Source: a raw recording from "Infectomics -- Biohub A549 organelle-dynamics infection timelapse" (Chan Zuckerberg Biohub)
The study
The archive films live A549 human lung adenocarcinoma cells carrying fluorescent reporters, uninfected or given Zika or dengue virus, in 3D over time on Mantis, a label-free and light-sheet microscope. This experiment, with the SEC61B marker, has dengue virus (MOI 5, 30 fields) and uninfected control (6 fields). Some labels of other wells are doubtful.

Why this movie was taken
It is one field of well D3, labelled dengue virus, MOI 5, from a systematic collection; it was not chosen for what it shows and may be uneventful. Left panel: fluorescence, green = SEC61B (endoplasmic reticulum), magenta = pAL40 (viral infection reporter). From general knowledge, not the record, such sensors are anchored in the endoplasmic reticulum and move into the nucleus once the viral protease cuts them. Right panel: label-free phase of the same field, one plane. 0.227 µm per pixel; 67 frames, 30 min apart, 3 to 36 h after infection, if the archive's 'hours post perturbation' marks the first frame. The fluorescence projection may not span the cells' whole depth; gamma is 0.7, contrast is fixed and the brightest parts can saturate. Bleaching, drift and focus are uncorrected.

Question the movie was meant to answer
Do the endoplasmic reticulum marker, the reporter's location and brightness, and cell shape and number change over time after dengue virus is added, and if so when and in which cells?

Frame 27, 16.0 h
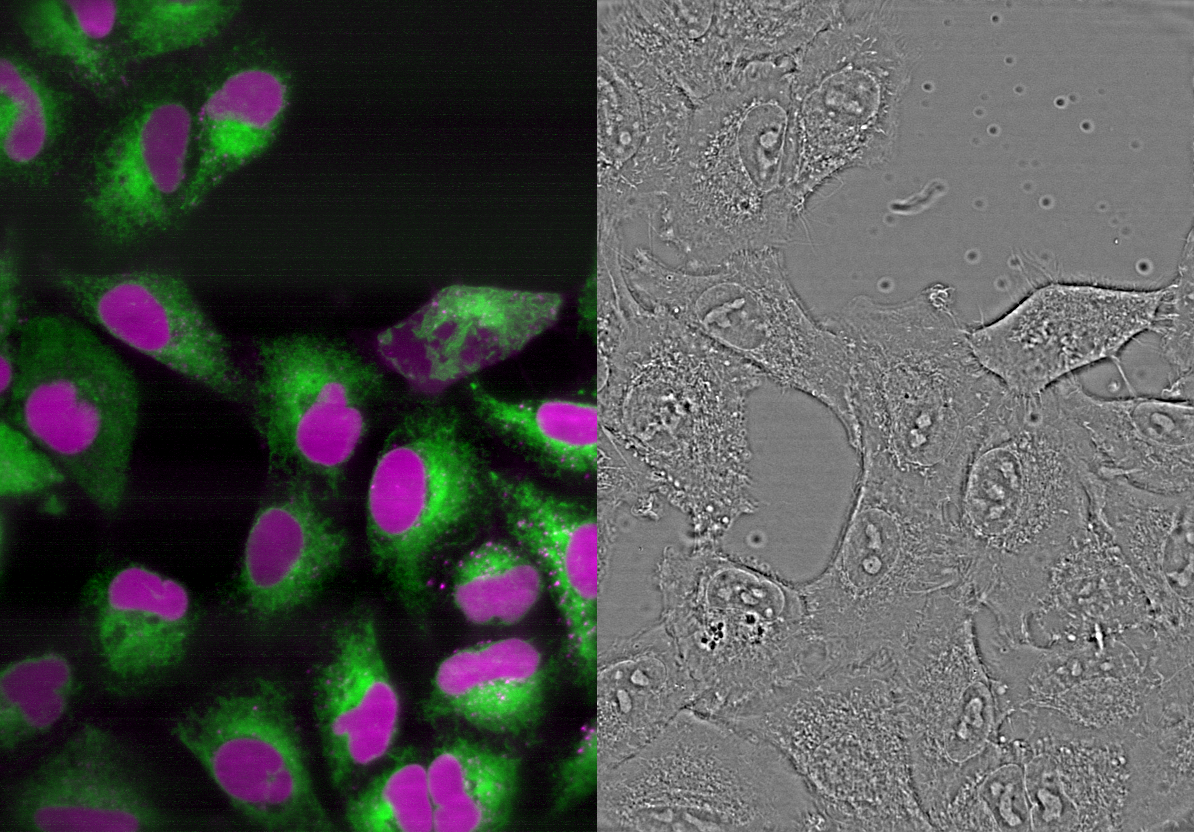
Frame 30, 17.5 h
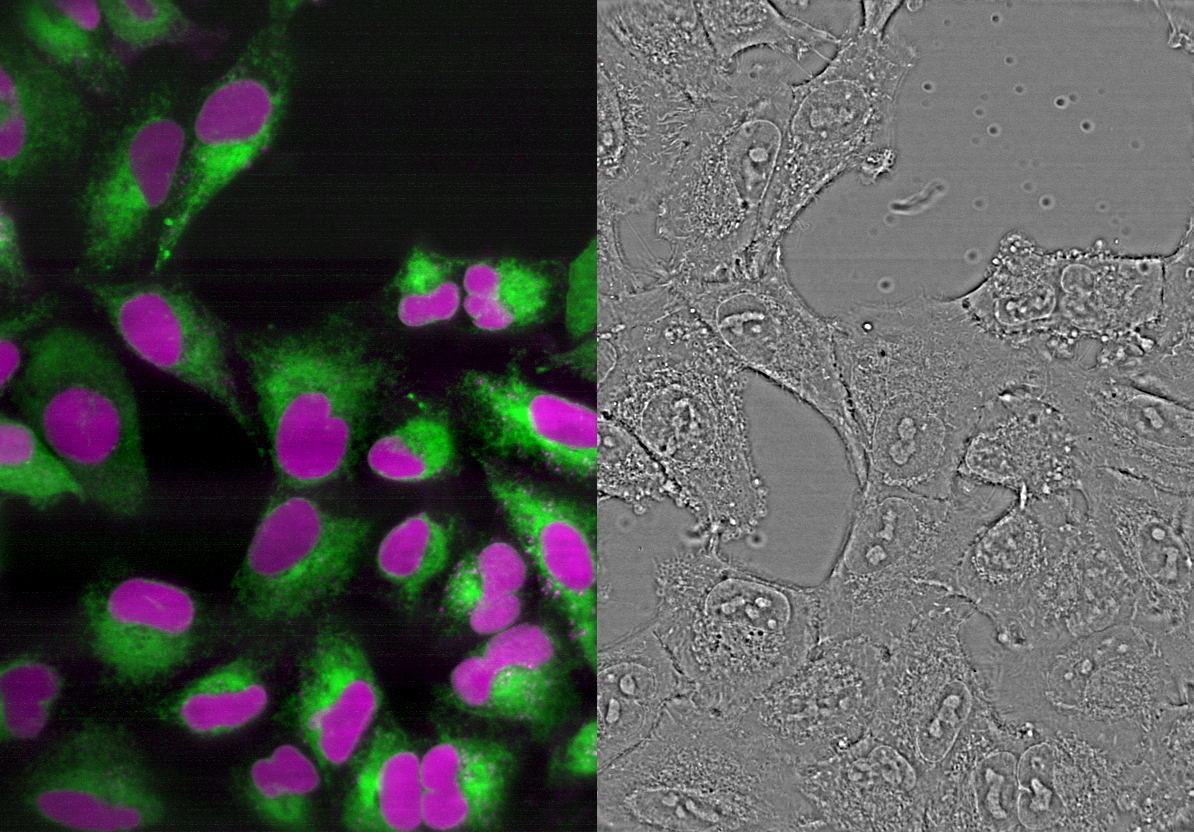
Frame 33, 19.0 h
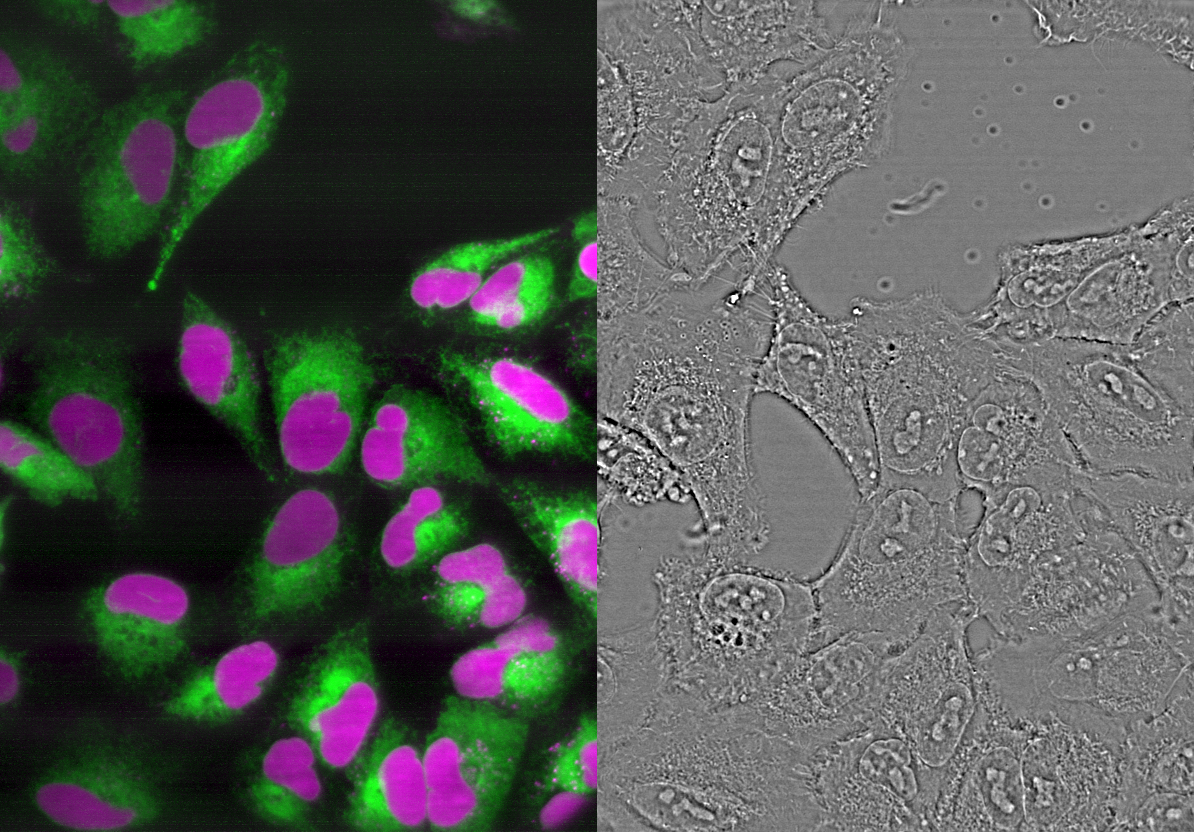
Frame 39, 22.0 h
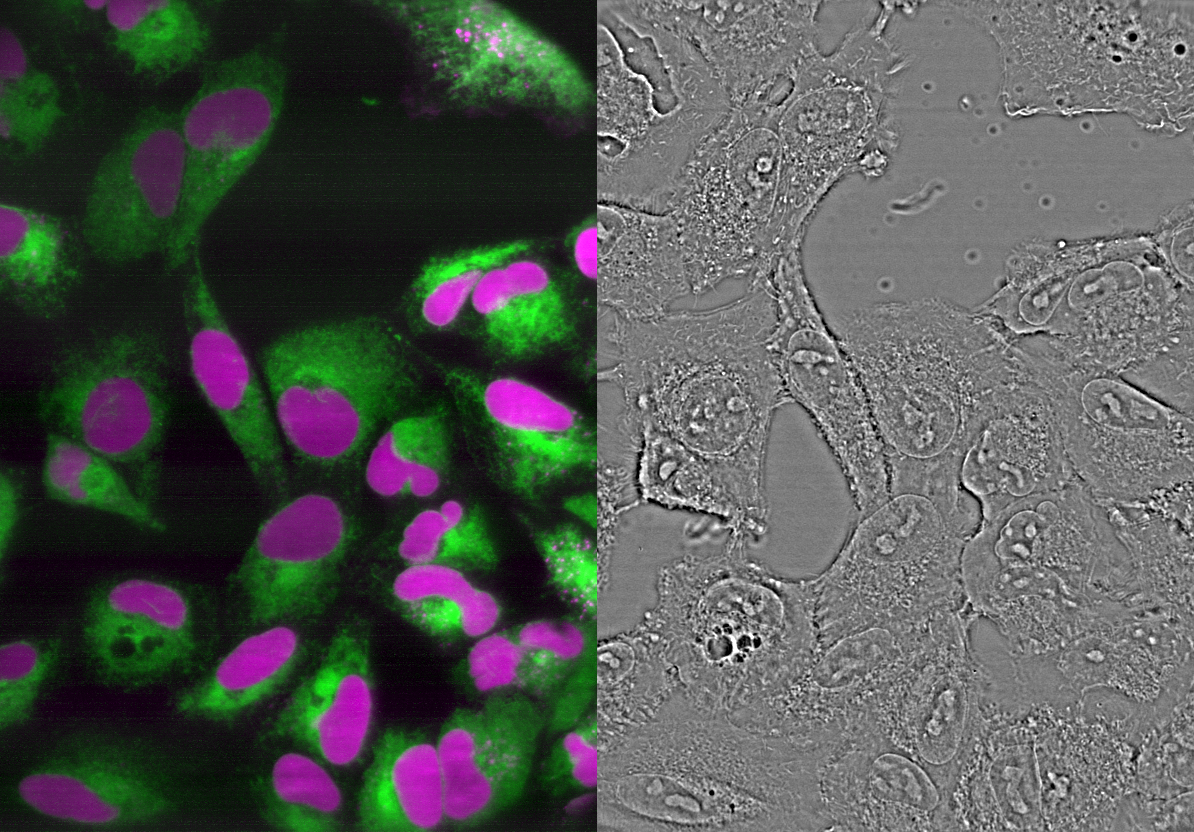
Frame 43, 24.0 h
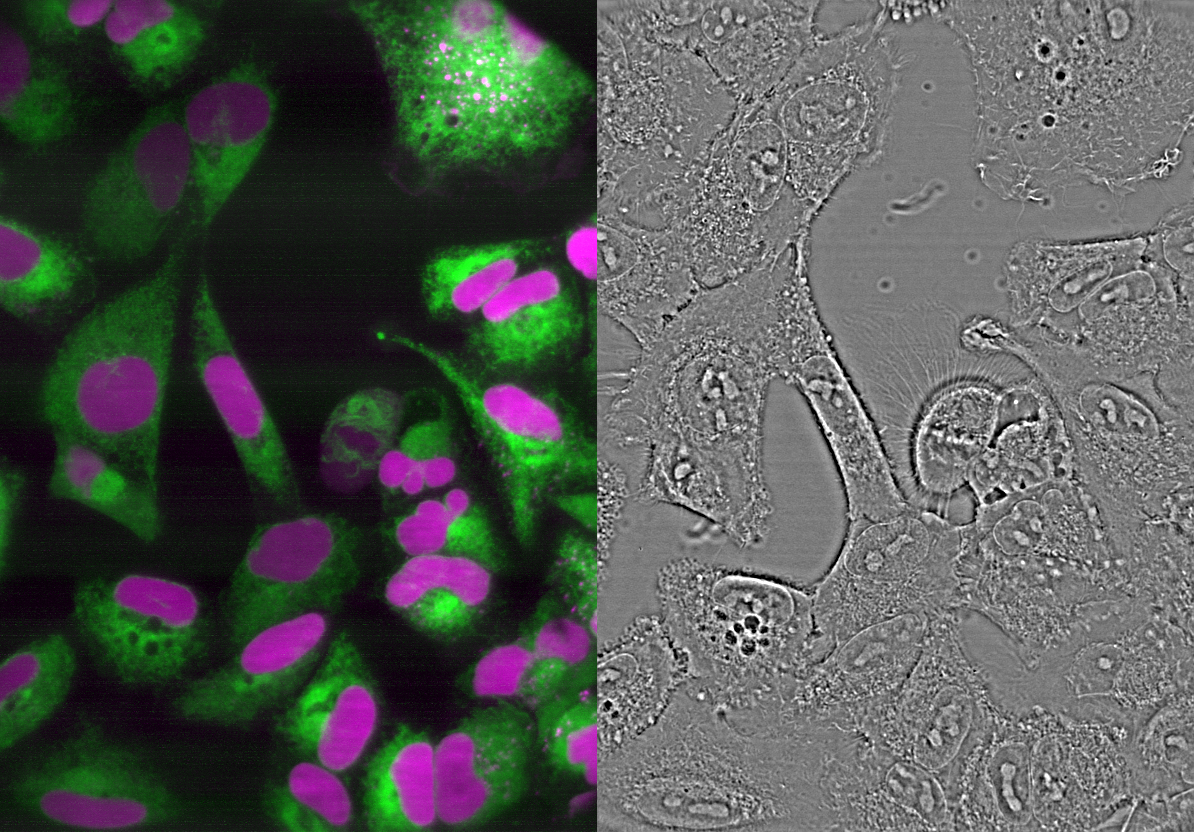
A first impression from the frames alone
Post-mitotic nuclei become deeply lobed; lineages that smooth out survive and lineages that stay lobed die. Seen: daughters of at least three divisions show two- or three-lobed, V-shaped or budded pAL40-filled nuclei within 0.5 to 2 h of division, often wrapped around a dense SEC61B cap. The upper-right pair smooths from about 20 h and is still spread at 36 h. The two lineages that stay lobed lose all four daughters by 35 h. One daughter carries a small round nuclear bud from about 21.5 h into its vacuolated stage near 30 h. Inference: either envelope reassembly around crowded ER or chromosome missegregation could set the shape, and failure to smooth may mark a vulnerable cell. The numbers are small, and sisters are not independent.

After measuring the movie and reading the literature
Lobed nuclei after division appear without virus too
After dividing, some of these lung cancer cells have lobed nuclei for hours; this was deep in 6 of 8 daughters in a dengue-treated field but also in 4 of 11 daughters of cells with no sign of infection, and those four lived, so lobing is not shown to be caused by dengue or to foretell death.

When a cell divides, its nuclear envelope is rebuilt and the nucleus swells again. The first reader saw daughters in a dengue-treated A549 field with deeply lobed nuclei round a cap of endoplasmic reticulum, and suggested that those which fail to smooth out die.

The tests that would settle this could not be run: secure uninfected wells, one reporter-independent mask, survival by lineage, and DNA or lamin staining. What follows is what was seen.

The lobes are real. Of 8 daughters in 4 divisions, 6 had solidity below 0.85 at some frame, down to 0.71-0.75 in A1, against 0.93-0.98 in an undivided neighbour. All four daughters of A and B were dead by about 35.5 h.

The rule as written fails in one of those four: A1 smoothed to 0.96-0.97 by frame 52, stayed so for about 3 h and died. A weaker association remains: 3 of 4 daughters that died were misshapen, and 3 of 4 still present had smoothed; the fourth, D1, was lobed and retracting. Outside these lineages, one undivided cell with a smooth nucleus burst, and another became lobed only hours before dying.

Envelope reassembly cannot be the only cause: B's daughters were oval half an hour after division and lobed later, and A's mother was already notched.

Lobing also occurs where the reporter never entered the nucleus. In D2, whose label is doubtful, and C2_0001, labelled uninfected but in an unusual row, 4 of 11 usable daughters were deeply lobed, one for about 14 h, and 4 of 4 survived. Against my reading, the other 7 were milder or smooth, so deep lobing was commoner in D3. The masks differ (reporter filling against dark holes), the cut was set afterwards, and sisters are not independent, so this difference is neither established nor excluded. Projection could alter the depth of a notch; phase outlines of two late nuclei argue against it creating the lobes.

The best explanation (inference, about 60%) is mainly ordinary A549 nuclear shape variation around division, with infection killing cells separately. A viral ER compartment may add to it: compact caps sit in the notches, and such compartments are published (PMC10754076). Missegregation, known for Zika in neural progenitors (PMC5180086), is untested.

The record does not mention the effect. The nearest paper opened describes post-mitotic nuclear blebs in uninfected fibroblasts that persist or resolve (PMC13761373); only the whole-nucleus form in these A549 daughters is added here.

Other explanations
Rivals 1-3 are not exclusive of the best explanation or each other; each figure is the chance that it contributes materially.
1. Viral ER compartment deepens or prolongs the fold (about 35%). FOR: compact bright SEC61B cap in the notch; 6 of 8 against 4 of 11; B oval first, then lobed; flavivirus perinuclear ER compartments are published (PMC10754076). AGAINST: same kind of notch in 4 of 11 daughters without reporter translocation; A's mother was notched, and the causal step is not seen.
2. Infection-caused missegregation (about 10%; for B2's one bud about 30%). FOR: 1 of 8 daughters has a small separate bud; Zika does this in neural progenitors (PMC5180086). AGAINST: no DNA marker, no lagging chromatin resolved, lobes reversible in A1.
3. Failure to smooth marks a vulnerable infected cell (about 20%). FOR: 6 of 8 D3 daughters fit; in D4 one lobed bright cell died near frame 34 and its smooth neighbour lived (kinship not established). AGAINST: A1; 1 undivided smooth death; 4 of 4 lobed control daughters lived; a D4 daughter trilobed at frames 23-28 smoothed and persisted. Controls cannot exclude a risk limited to infected cells.
4. Dying deforms the nucleus (late contribution, about 30%). FOR: cell E (1 cell), D1's late fall to 0.71. AGAINST: A2 and A1 lobed about 10-16 h before death.
5. Projection or overlap artefact as the whole effect: under 5%. Phase shows matching nuclear outlines late in the film for B1 and D1; but exact depths may be projection-dependent, since a tilted or partly imaged nucleus can look notched.

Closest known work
Nearest opened: PMC13761373 (passages): uninfected mouse fibroblasts, nuclear blebs typically form within 12 h of mitotic exit; some last, some are resorbed. Same: post-mitotic onset, persistence, NLS reporter. Differs: local blebs, not whole-nucleus lobes; cell type. Left as new: only a description of whole-nucleus lobing in A549 daughters, with and without reporter translocation.
PMC5180086 (opened, a check, passages): Zika in human neural progenitors; more abnormal mitoses than mock, with laggards, micronuclei, progeny death. Differs: virus, cell, histone marker, mock control; no lobing or smoothing in the passages seen.
PMC10754076 (opened, a check, passages): flavivirus concentrates ER in perinuclear compartments; nuclear lobing not analysed in the passages seen.
PMC9640912 (opened, a check, passages): dengue protease-released NLS reporter plus ER marker, live; no lobing in the passages seen.
PMC10308086 (abstract only): nuclear shape from deformations accumulating after mitosis.
PMC10766649 (abstract only): SUN2 and flavivirus cytoskeletal rearrangement.

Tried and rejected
Unseeded thresholding merged sisters; replaced by seeded propagation. Not used there: C after frame 42, bottom pair n4/n5, B2 after about frame 59 (label jumps to a neighbour), n1 after about frame 57. Hole segmentation in D2 first lost P2, repeated with reseeding; T1 rejected as leaking. Control values with clipped areas (about 50 square µm or less, e.g. V2 0.72 at frame 22, P1 0.84 at 17) were not counted; some Q1 early masks (61-69 square µm, 0.70-0.80) may be partly clipped, though a check shows the bend. The hole method was not cross-validated on D3, and the 0.85 cut was chosen after seeing the data. One bad exposure in C2_0001 (frame 40) was ignored. No statistical test was run.

